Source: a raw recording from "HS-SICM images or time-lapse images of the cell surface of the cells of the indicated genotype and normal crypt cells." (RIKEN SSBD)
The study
The authors use high-speed scanning ion conductance microscopy (HS-SICM), in which a glass nanopipette maps surface height without contact or labels, to image living cells from mouse intestinal organoids (normal crypts and tumours with different driver mutations) and from human colon cancer organoid lines (C3, C14, C45) with or without TGF-β.

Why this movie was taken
It is the one recording of line C3, stimulated with TGF-β (dose and timing unknown; inferred to precede the recording); C3 has no unstimulated counterpart. C3's genotype is unknown. Single top-down view; colour is relative height, dark brown low through gold to white high (usual convention, no colour bar). Lateral scale is unknown; the field is inferred to be a membrane patch some micrometres wide, about 50 x 50 scan points interpolated to 400 x 400 pixels. 34 frames, listed as 26.1 s apart, 0 to 861 s. The 5th frame (104 s) is a faulty black scan. Frames appear individually levelled, so overall rise or fall is lost; they are not aligned, so a whole-pattern shift may be cell movement or drift. Vertical streaks or steps and single-point specks are probably artefacts.
Question the movie was meant to answer (inferred): what is the surface topography of TGF-β-stimulated C3 cells, and does it change over about 14 min?

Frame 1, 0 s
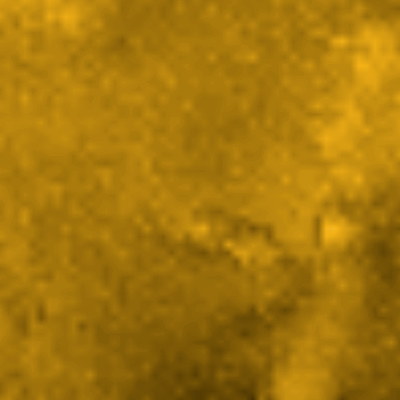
The subject is the surface of human colon cancer cells, line C3, already exposed to TGF-β. A cell surface like this is plasma membrane held over a cortex of actin and myosin. Actin polymerisation pushes up microvilli, ruffles and ridges, myosin tension flattens or dimples the membrane, and membrane traffic adds and removes area. In other epithelia, TGF-β acts through its receptors and SMADs over hours to days to loosen junctions and build actin-rich, motile edges, with faster Rho-family signalling in some cells. Many colon cancers have lost part of this pathway, and whether C3 can respond is unknown. The recording asks whether the surface remodels over 14 minutes, long enough for cortical actin to turn over many times; without an untreated C3 control, it cannot show what TGF-β caused.

At the start, the membrane forms a broad, gently uneven plateau without a regular carpet of resolved microvilli, though coarse sampling could hide them. A higher ridge flanks the plateau, which ends in a ragged step with small raised knobs. Beyond it the surface falls into a basin, bordered by a raised lobe. The step is possibly a ruffle or cell margin, and the basin a thinner region or a dip between cells. One scan cannot reveal motion, and the finest speckle may be noise.

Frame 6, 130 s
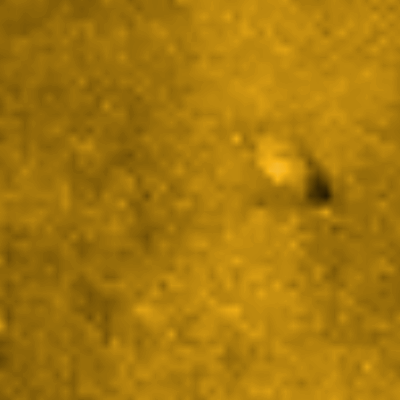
The membrane smooths over the first 78 seconds while the whole surface pattern slides about seven scan points, a seventh of the field. The basin loses nearly half its depth within 26 seconds, the lobe blends into the plateau, and the ragged step with its knobs fades within about 50 seconds, leaving only a faint bulge and a small hollow. The step's place stays in view, so drift did not remove it, and fading that fast fits a ruffle or fold sinking back better than a stable cell margin. Probably its actin disassembled and cortical tension pulled the membrane smooth, although frame levelling may exaggerate the loss of broad relief. The flanking ridge lies on the side toward which the pattern slides, so much of it may simply have left the field. A small mound enters at the opposite corner and flattens by 78 s.

By 130 s, the surface carries a rounded knob beside a steep, compact pit, both several scan points wide. A local protrusion next to a membrane infolding, perhaps a macropinocytic cup, could look like this, as could a gap beside a fold. But after the failed scan at 104 s no surface detail matches the earlier membrane, so the probe may have resumed over a different patch or misread the height. Whether the pair persists will help decide.

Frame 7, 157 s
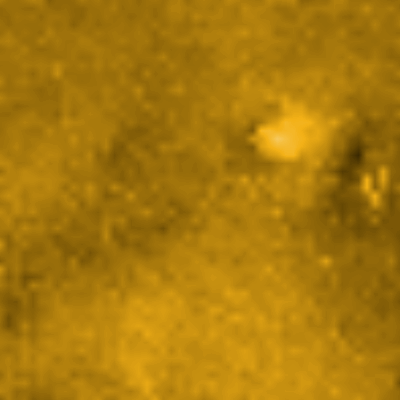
The knob and pit persist into a second scan, so a real membrane structure now looks likelier than a one-scan misreading. The cell is enlarging the protrusion: within 26 seconds the knob grows to roughly twice its width and stands higher above its surroundings. Branched actin assembling beneath it could push the membrane out this way. A bleb, in which pressure inflates membrane detached from the cortex, could also expand this fast, and height alone cannot separate the two.

The pit meanwhile becomes shallower and opens into a wider depression, with its deepest point farther from the knob. That spreading fits a relaxing fold or hollow better than a macropinocytic cup narrowing to close, so I favour the cup less. Both features also shift the same way, which may be cell movement or drift, but drift alone would not separate them or change their sizes. The short spikes beyond the pit are too close to single scan points to call microvilli.

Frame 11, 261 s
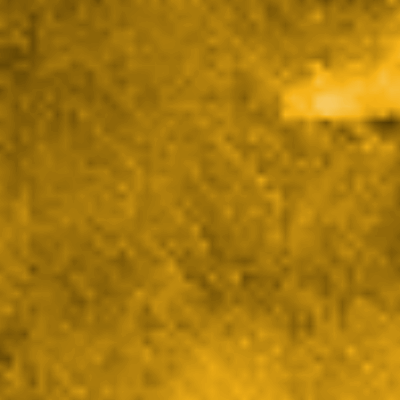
The cell draws the rounded knob out into a ridge, then makes it much thicker and taller. By 183 s the protrusion is lower and elongated, at 209 s it is bent into a hook, and by 235 s it is a narrow ridge running to the edge of the field. Within the last 26 seconds it rises and broadens severalfold. This reshaping into a bent, then linear fold, with a second surge, fits a ruffle fed by renewed branched actin better than a bleb, which usually stays rounded, so I now favour the ruffle.

The old depression has faded, leaving only a narrow trough along the ridge's flank. A neighbouring cell's edge sliding over this membrane could also produce the surge, since the ridge continues out of view. Its very straight flank may be partly a scan-line effect. Elsewhere the membrane shows only shallow relief, so the strong remodelling is local. TGF-β's part in it remains untested.

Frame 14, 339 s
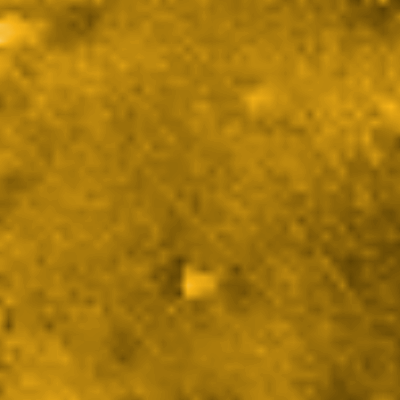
The cell lets the large ridge subside while it raises a second protrusion some distance away. The ridge stays tall at 287 s, is clearly lower by 313 s, and by 339 s leaves only a faint mound where its tip was. It flattens in place, its tip even creeping slightly farther inward. That fits a ruffle losing its actin support better than a neighbouring cell's edge, which should pull back toward the field edge.

By 287 s the second protrusion is a low oval mound in a shallow moat. It lengthens by 313 s, then contracts by 339 s into a steeper knob about half as long. Probably a local actin burst pushes it up and cortical contraction then gathers it, though a bleb remains possible. The moat could be membrane drawn down around its base or a probe effect beside a steep feature. A new high spot enters at the opposite edge, too incomplete to identify. Protrusion thus appears brief and recurrent, at changing sites.

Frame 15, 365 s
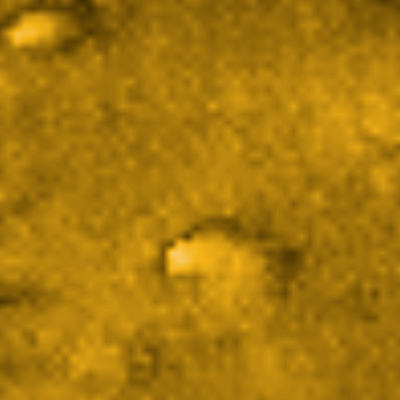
The cell re-expands the second protrusion instead of drawing it in: within 26 seconds the compact knob becomes an arched fold nearly three times as wide, tallest at one end. My earlier idea that contraction was gathering the knob therefore needs revising, since any contraction was only a pause. The fold has a steep, curved outer face and slopes gradually into the membrane behind it. That asymmetry fits a ruffle pushed along one front by branched actin better than a bleb, which should be more evenly domed, though pressure could still contribute. The moat now follows the curved front and deepens into a hollow at the far end, perhaps membrane pulled down beside the fold, or a probe effect at its steep side.

The high spot at the field edge now shows as an oval mound farther inward, while the fold's tall end extends the opposite way, so drift alone cannot explain both. The old ridge's remnant is no longer distinct. Two sites are now raised together.

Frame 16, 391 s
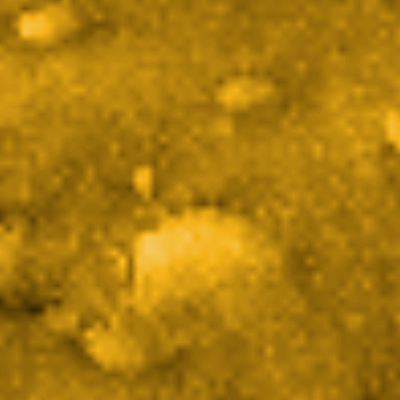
The cell broadens the arched fold into a lobe and raises membrane at several other sites, so protrusion is no longer confined to one or two places. In 26 seconds the fold's footprint grows about two and a half times: it becomes roughly 1.7 times as wide and half again as deep. Its steep front advances three or four scan points and its tallest end pushes outward against the general drift, while its rear margin moves back only slightly. Branched actin still probably drives the front, which remains tallest at the same end. However, the high part thickens from a narrow crest into a broad plateau about three times as deep, so this is less like a thin ruffle and more like a lamella-like lobe, and pressure-driven swelling may contribute.

The moat shrinks to short remnants and the hollow at the far end fades, perhaps because the lobe advanced over part of this lower membrane. The older mound near the field edge barely moves, so drift cannot explain the growth. A new oval mound appears between these sites, and a faint swelling behind the lobe sharpens into a mound. The smallest knob spans only about two scan points and needs another scan to confirm it.

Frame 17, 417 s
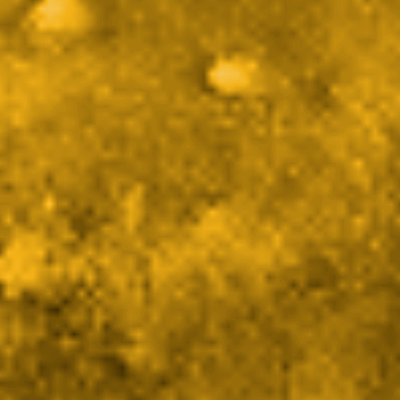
The cell lets the broad lobe collapse within one 26-second interval while other sites keep rising. Its tallest end disappears and its peak height falls by about half, leaving a low swelling whose crest lies close to the old front. It therefore sank roughly in place, probably because its actin support was lost or the pressure behind it fell; the large ridge earlier subsided the same way, but over about two intervals. The mound behind the lobe sinks too, but a small bump remains where the general drift should have carried it, so that site is weakened rather than erased.

Meanwhile the oval mound becomes more than half again as tall and steeper on one side without spreading much, and the mound at the far corner enlarges. Frame levelling could not easily raise some sites while lowering others, so control of protrusion looks local. A mound also broadens at the near edge, but the whole pattern is sliding inward from that edge by two or three scan points per scan, so part of it may simply be coming into view. The oval mound hardly moves with that slide, which hints at some movement of its own. The tiny knob survives only as a faint streak, and the speckled pits beside the edge mound may be noise.

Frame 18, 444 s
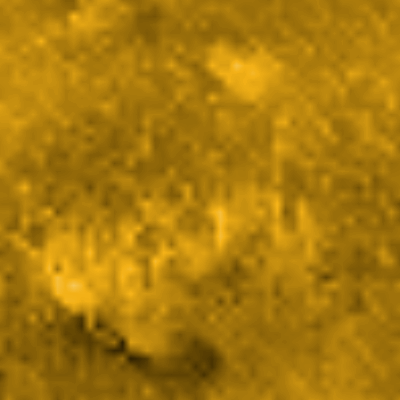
The cell now carries its strongest relief in the near-edge mound, with a steep, ragged front there, while both upper mounds relax. This mound gains a higher crest, and its sharp side now faces a trough that has joined up from scattered low spots and deepened slightly. Some of the pits I called possible noise were therefore probably real low membrane. The small bump left behind the old lobe lies where the front's far tip now forms, so the front may have joined two raised sites. Branched actin may be pushing up this fold beside drawn-down membrane, but a gap between cells would also give a sharp step, and probe error may roughen it.

The oval mound becomes lower, broader and less steep, while the corner mound sinks to a faint swelling, as if actin support or local pressure is falling. All three mounds move the same way, as the whole pattern does, so part of the near-edge mound's larger size is membrane carried into view. Drift cannot explain the higher crest there or the falling mounds, though. The collapsed lobe stays low, and the narrow streaks over it are probably scan artefacts.

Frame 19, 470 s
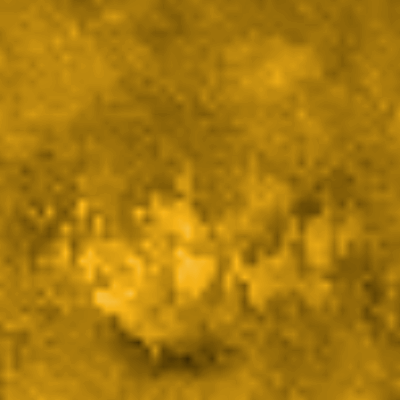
The cell keeps its near-edge fold and raises several knobs and patches behind it, so the surface there becomes rougher and more broken up. The fold's crest and steep front persist into a second scan, which supports a real structure. They shift by about the same amount and in the same direction as the oval mound, so this is mostly drift or whole-cell movement, not the fold advancing.

Two thick patches now stand behind the front where there had been only streaks and a faint swelling, and lower, uneven patches rise near the collapsed lobe. Probably new actin-driven folds are forming over a wider area, though the straight-sided patches and narrow spikes may be partly scan error over rough membrane.

The trough shortens and its broad shallow end fills in. That slightly favours membrane dipping beside the fold over a lasting gap between cells. The oval mound keeps flattening and spreading and the corner mound is nearly gone, consistent with continued loss of support there.

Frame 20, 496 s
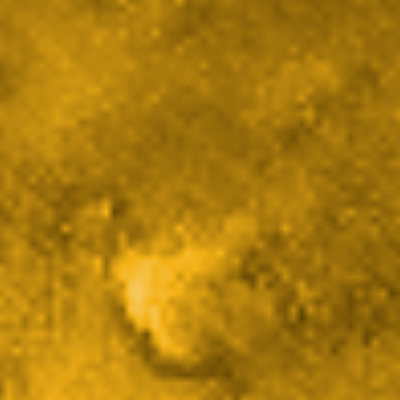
The cell consolidates its broken-up relief into one smooth-topped lobe with a taller, longer crest. Within 26 seconds the crest extends along much of the steep front, and a lower arm reaches back from it, while the separate thick patches and most of the knobs disappear. Branched actin is probably still building along this front, with smaller folds perhaps merging into the lobe behind it. However, such complete loss of the straight-sided patches and spikes suggests that many were scan error or very brief, so my idea of new folds forming over a wider area now looks weaker.

The front and the fading oval mound shift similarly, so drift or whole-cell movement explains most of the displacement, but not the lobe's growth. The trough becomes shallower and now wraps farther around the front, as it did around the earlier arched fold. That again favours membrane dipping beside a protrusion, or a probe effect there, over a fixed gap between cells.

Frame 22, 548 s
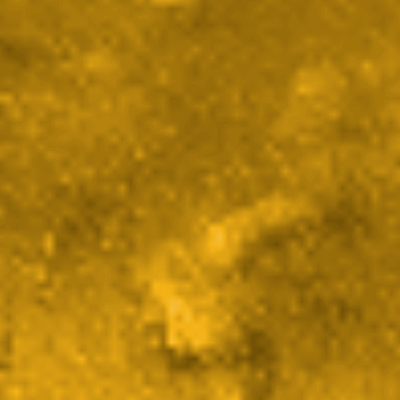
The cell dismantles the broad lobe and redistributes its relief into two narrower folds. In the first 26 seconds the tall crest drops and breaks into small peaks and the membrane behind it sinks, while the backward arm lengthens. By 548 s a lower gap separates the shortened front from the arm, now a smooth, curved ridge with a higher knob at its near end. Probably actin support is failing across the lobe but persists or renews along these two lines; pressure loss could also flatten the middle.

The front's upper part recedes several scan points while its tip moves less and the faint oval mound ends near where it began, so drift alone cannot explain the loss. A trough now follows the arm's steep side as another persists at the front's tip, again linking low membrane to folds, although probe effects remain possible. The straight-sided patch beside the front lasted only one scan, so it may have been an error or a brief ruffle.

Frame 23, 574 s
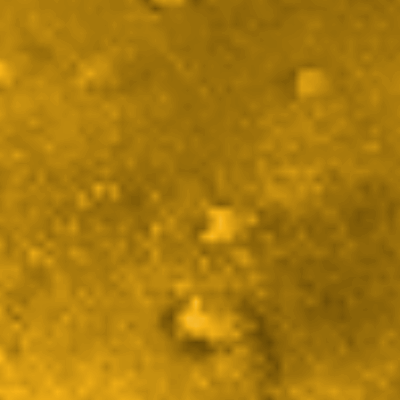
The cell dismantles both narrow folds within 26 seconds and keeps only compact knobs at points along them. The curved arm flattens along most of its length, leaving scattered low bumps, yet the knob at its near end stays almost in place and becomes isolated and steep-sided. The front loses its upper part and contracts to a short mound at its former tip. My suggestion that actin support persisted along two lines therefore held for only about one scan; probably it now survives at a few foci while cortical tension flattens the membrane between them.

Farther off, a faint, diffuse mound also sharpens into a smaller, steeper knob without moving, so drift cannot explain the change. Small local blebs remain possible, and coarse sampling may make the knobs look squarer than they are. The trough beside the arm largely fades, while low membrane now surrounds much of the remaining mound, again tracking raised relief, although a probe effect could contribute.

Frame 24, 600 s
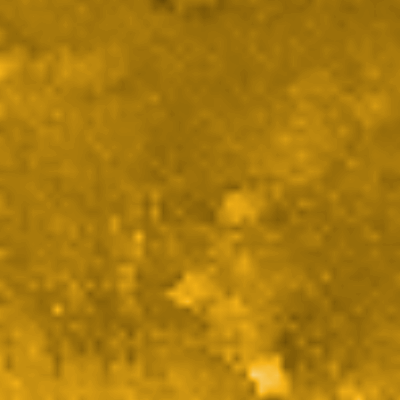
The cell rejoins part of its broken relief into a fold: within 26 seconds a raised band runs from the remaining mound to a tall new peak near the field edge, over or beside the trough. Branched actin probably drives this renewed ruffling. The two foci I thought had kept their actin support look less stable now, since the isolated knob broadens and loses its steep sides, while low uneven membrane lies between it and the band.

Farther off, the knob that had sharpened sinks almost in place to a faint swelling after a single scan, which fits a very brief protrusion or a small bleb retracting. The mound and the nearer knob both shift away from the near edge, by unequal amounts, while that distant swelling barely moves. Local movement or drift during the scan could therefore have carried the peak in from outside the field, and only its persistence will help decide. The trough now lies along the band's outer side, again following raised membrane.

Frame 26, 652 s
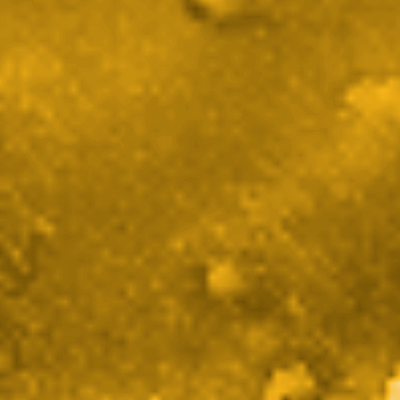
The cell lets its rejoined fold break up and shifts relief to compact sites and the field margins. Within 26 seconds the raised band dissolves into low bumps, its tall peak sinks and broadens, and the isolated knob flattens to a faint swelling. The band was therefore another very brief ruffle, probably losing its actin support. The peak lasts through all three scans, so it is real membrane, although whether it grew or drifted into view stays open.

The mound at the band's other end fades by 626 s, then sharpens by 652 s into a steep knob beside a new hollow, probably through a fresh burst of actin or a small bleb. These features move sideways together, suggesting drift or whole-cell movement. However, the swelling at the side margin they approach becomes a broad mound that extends inward against that shift, so its growth looks real. A very tall corner peak and a mound bordered by a curved trough at the far edge are too incomplete to identify.

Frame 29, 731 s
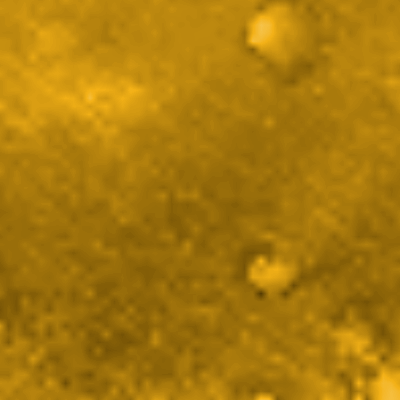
The cell now holds its clearest relief in two compact protrusions, which outlast the ruffles that rose and fell within a scan or two. The knob persists through all four scans over 79 seconds, first staying compact, then turning in the last 26 seconds from slightly tall and narrow to a wider, notched, kidney-shaped mound with small pits at its base. Its footprint barely changes as it does so, so this looks like raised membrane being rearranged rather than a second bump growing. Actin shifting beneath the knob, a bleb changing shape or probe error at its steep sides could each do this.

The far-edge mound comes into view as a rounded dome with a high, steep side. Both shift sideways similarly, so that displacement is mostly drift or whole-cell movement. However, the dome's inner edge and trough also move toward the knob, suggesting local growth or movement. Its shape makes a bleb plausible again.

The side-margin mound sinks by 678 s and is then carried out of view, so its later course is unknown. Near the corner, a broad, low lobe is distinct only at 704 s, perhaps another short-lived ruffle.

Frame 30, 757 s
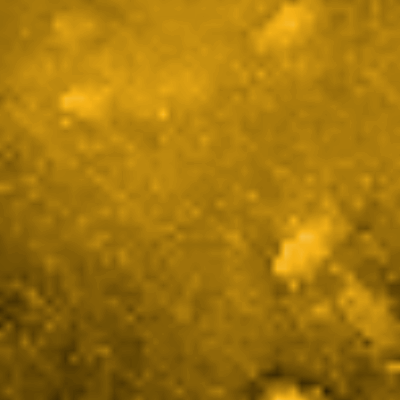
The cell builds its compact knob into a taller, oblique ridge while the dome at the far edge subsides, so the two protrusions I described as outlasting the others now diverge. Within 26 seconds the knob loses its notch and basal pits, gains about half again in height and becomes roughly two thirds longer, with a steep, stepped flank on one side and a gentler slope on the other. Renewed branched actin probably extended it into a ruffle-like fold. The dome loses its rounded outline, steep side and trough, leaving a lower, elongated swelling. A retracting bleb or a collapsing actin fold could both do this.

Both structures now lie along the same diagonal, which might suggest distortion by movement during the scan. However, a ragged patch nearer the corner lengthens along a different diagonal, so local reshaping is likelier. The ridge shifts much farther than the dome, so uniform drift cannot explain its displacement. On the opposite side, a diffuse swelling gives way to a small, sharper mound, not yet confirmed by a second scan.

The broadest change is a wide basin that opens between the ridge and the near corner, over about a seventh of the field. Membrane may have sunk there or lower membrane entered view, though levelling could exaggerate it. At the near edge a new mound begins to show behind a dark trough.

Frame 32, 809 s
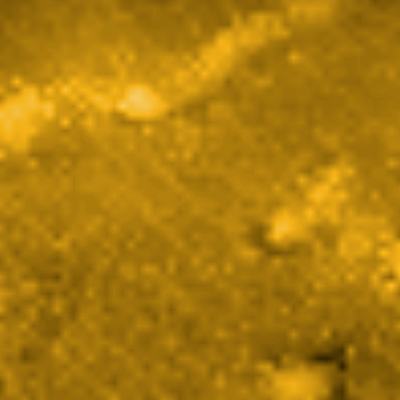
The cell gathers its distant relief into one long fold while the nearer ridge swells and breaks up. By 783 s the swelling left by the dome has lengthened severalfold into a band, so it was not simply subsiding, and I now favour an actin-supported fold over a bleb there. By 809 s the band meets the small mound, now confirmed as real and clearly taller, and ragged raised membrane runs on to a growing side-margin mound. The small mound moves about five scan points toward the band in the last interval while the surface as a whole moves about one, which drift alone cannot produce. Branched actin probably links these sites into a ruffle, although a line this long could be a cell margin.

The ridge broadens to a lobe by 783 s, then splits into a knob beside a new trough and a lower, rough arm. Next to it, the ragged patch tightens into a tall knob, then flattens, perhaps as actin support fails. The mound newly arrived at the near edge, unrelated to the earlier near-edge fold, advances inward about as far as the ridge's tip, so this is mostly drift. The wide basin shrinks by 783 s and is nearly gone by 809 s, as quickly as it opened, which suits a brief dip or a levelling effect better than lasting thin membrane.

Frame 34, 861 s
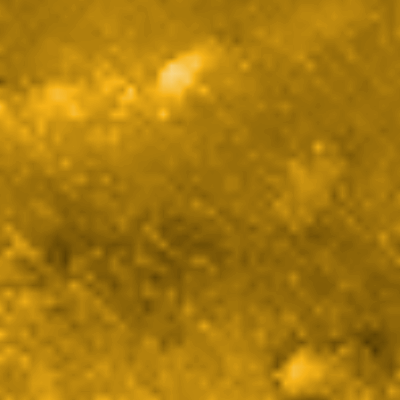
The cell first strengthens one half of its long fold, then dismantles most of it within about 26 seconds. By 835 s the mound and ragged membrane toward the side margin form a continuous, taller ridge, while the opposite half fades except for a new knob. By 861 s the ridge is lower and broken, leaving one tall, oblique mound between the former crest and that knob. The two may have merged as branched actin renewed locally, or one grew and moved. The newer near-edge mound hardly shifts after 835 s, so drift alone is unlikely. Such uneven loss favours a ruffle over a stable cell margin.

The split ridge collapses in place to a diffuse swelling by 835 s, and its trough vanishes with it, again linking low membrane to relief. The near-edge mound persists while its neighbouring hollow shallows. A broad, shallow basin also appears, though levelling may contribute.

Over 14 minutes, this C3 surface therefore remodels repeatedly and locally, without settling. The pattern has also slid one way by about four fifths of the field since 339 s, by whole-cell movement or drift, so most of the early membrane has left view. Allowing for that slide, the fold of 444 s and the ridge that has just collapsed lie at nearly the same place, so one site probably stayed active for over six minutes. Actin-driven ruffling is the likeliest cause, but TGF-β's contribution remains untested.

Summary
The plasma membrane of these TGF-β-exposed C3 cancer cells lies over an actin-myosin cortex, where actin assembly can push up folds and tension can flatten them. The membrane began as a gently uneven plateau with a ragged step (0 s), which smoothed by 78 s. After one failed scan, with no matching surface detail, a knob beside a pit (130 s) became a large ridge by 261 s and subsided by 339 s. A second protrusion widened into an arched fold (365 s) and a broad lobe (391 s), then collapsed by 417 s. A near-edge fold came fully into view (444–470 s), grew into a lobe by 496 s, broke into narrow folds and knobs (548–574 s), shrank to a knob (652–731 s), rose again as a ridge (757–783 s) and collapsed by 835 s. A long distant fold built up by 835 s and was mostly dismantled by 861 s. Meanwhile the whole pattern slid one way, by about four fifths of the field between 339 and 861 s, so new membrane kept entering. Ruffles repeatedly fed by branched actin are the likeliest cause, since structures bent, branched and collapsed locally. Some rounded domes may have been blebs. Neither actin nor pressure was measured.

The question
The movie answers the question partly. It shows that the surface is a gently uneven membrane carrying a few folds, lobes and knobs, without a resolved carpet of microvilli, and that this relief changes throughout the 14 minutes. Because the pattern slides, frames far apart show largely different membrane and cannot be compared point by point. The clearest evidence is in neighbouring scans, which share most of their membrane: 235–261 s (ridge surge), 391–417 s (lobe collapse while other sites rise) and 835–861 s (fold loss). Opposite local height changes make drift or levelling unlikely as the whole explanation. The slide itself may be cell movement or instrument drift. Absolute heights and overall swelling cannot be judged. Without an unstimulated C3 recording, TGF-β's effect is not tested.

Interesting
1. Low membrane borders several protrusions and changes with them (365, 496, 548, 652 s). It lies on different sides of different protrusions, so a fixed scan-direction shadow is unlikely. Membrane may be drawn down beside a growing fold, or the probe may misread steep sides. I am confident of the association, not its cause. Scanning in different directions with a membrane dye and confocal sections would separate these.

2. One protruding site probably lasts more than six minutes. Allowing for the slide, the fold of 444 s, the mound of 574 s, the knob of 652–731 s and the ridge of 757–783 s stay at nearly the same place, although the relief there nearly vanished at 626 s. Other sites rise and fall separately (391–417, 731–757 s). A lasting patch of actin regulators or adhesion could re-fire there, or a fixed structure below could lift the membrane. Confidence in the shared location is moderate, in its cause low. Imaging Rac activity and actin with height, while tracking fixed beads to measure drift, would help.

3. Folds sometimes shrink to compact knobs (548–574 s), and some knobs widen or lengthen into a larger ridge (130–261, 704–757 s). The shrinking fold and the later ridge lie at the same site, so persistent actin foci might seed ruffles, though small blebs are possible. Confidence is moderate to low. Faster scans with labelled actin and membrane, plus Arp2/3 or myosin inhibition, would distinguish these.

